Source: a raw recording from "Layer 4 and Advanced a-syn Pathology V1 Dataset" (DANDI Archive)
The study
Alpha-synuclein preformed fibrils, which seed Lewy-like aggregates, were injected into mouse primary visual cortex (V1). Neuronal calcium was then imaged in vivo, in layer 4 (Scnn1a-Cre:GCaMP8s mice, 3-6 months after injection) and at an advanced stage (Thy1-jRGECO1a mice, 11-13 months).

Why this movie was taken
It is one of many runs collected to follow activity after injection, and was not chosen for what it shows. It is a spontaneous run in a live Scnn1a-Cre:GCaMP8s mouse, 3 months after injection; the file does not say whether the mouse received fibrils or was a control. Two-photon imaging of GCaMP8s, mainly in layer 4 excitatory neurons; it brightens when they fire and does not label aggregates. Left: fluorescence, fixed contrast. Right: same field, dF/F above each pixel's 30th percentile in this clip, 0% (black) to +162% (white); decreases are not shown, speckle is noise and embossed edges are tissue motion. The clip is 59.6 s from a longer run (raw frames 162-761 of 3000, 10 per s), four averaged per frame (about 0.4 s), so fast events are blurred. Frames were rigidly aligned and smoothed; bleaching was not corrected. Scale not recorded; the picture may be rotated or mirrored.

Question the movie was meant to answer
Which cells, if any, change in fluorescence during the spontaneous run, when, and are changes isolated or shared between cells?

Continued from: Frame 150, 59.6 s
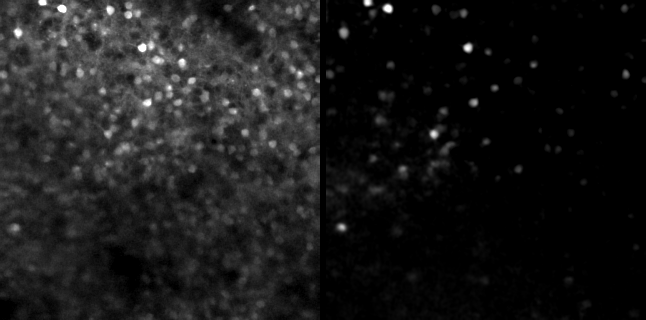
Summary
Layer 4 excitatory neurons in V1 receive thalamic input, excite one another and are restrained by inhibition; spiking lets in calcium, which brightens GCaMP8s until it is cleared. Over this spontaneous minute, two patterns ran together. A small, changing minority of neurons fired: a loose central group was strong at 0 s and quieted unevenly by 5.6 s, two neighbours in the sparse zone rose together by 18.4 s, spaced neurons along the active band dominated at 26.0 s, three neighbours burst at 39.2–40.4 s, a central neuron peaked at 42.4 s, and a scattered set was strong at 59.6 s. Beneath them, the neuropil rose and fell over most of the field: it peaked at 1.6 s, dropped between 9.6 and 10.4 s, built up to 27.2 s, and had deep lows at 43.2 and 49.6 s. Many of these swings occurred with cell outlines steady, so they probably report shared input to labelled dendrites and axons, with out-of-focus light contributing.

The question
Largely answered for this clip. Many separated somata in the active band, and fewer in the sparse zone, changed at staggered times; strong new onsets never coincided more often than independently shifted traces would. Among smaller upward steps, coincidence beyond chance with the tissue steady appeared only at 3.6 s; those at 8.8 and 52.8 s came with tissue motion. Local sharing was brief: the central group at 6.8 s, the pair at 17.6–19.2 s and the trio at 39.2–40.4 s. The neuropil, by contrast, was shared: regions across the field followed one another closely (median correlation 0.82, or 0.76 after removing slow change). Its largest steps usually did not coincide with changes in cell outlines, and larger outline changes often left it unaffected. Bright inactive somata changed less than neuropil, which argues against a simple illumination change. Lifts at 48.0 and 52.8 s do coincide with motion. In other work, V1 neuropil is likewise far more coherent across space than cell firing (PMC5519560). Frame averaging, display saturation and hidden decreases leave precise onsets and amplitudes unresolved. Treatment is unknown, so pathology cannot be assessed.

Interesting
First, the neuropil swings by up to about 20% within a second, and another run from the same animal shows similar field-wide swings, while one from a different mouse shows smaller ones. Arousal or movement is a plausible driver (moderate confidence); residual focal change could add to it. Pupil and running records and an activity-independent reference label would test this.

Second, a central neuron and an isolated lower neuron are both strong at 42.4–46 s and again from about 57 s. Their neuropil-subtracted traces correlate at about 0.76, higher than at any time shift tried, but about 2% of all cell pairs do as well and this pair was picked by eye, so ensemble membership is uncertain (low confidence). Repeating the test over all 3000 frames would help.

Third, several neurons stay raised for seconds and decline slowly. Prolonged firing seems likeliest (moderate confidence); slow calcium clearance or strong indicator buffering could contribute. Spike inference at 10 frames per second, then cell-attached recording, could separate these.

Finally, mean fluorescence falls by about a fifth over the minute. Bleaching or slow drift could cause this, and it makes early neurons look more raised and late ones less so, so the apparent thinning of weakly active cells need not be biological.

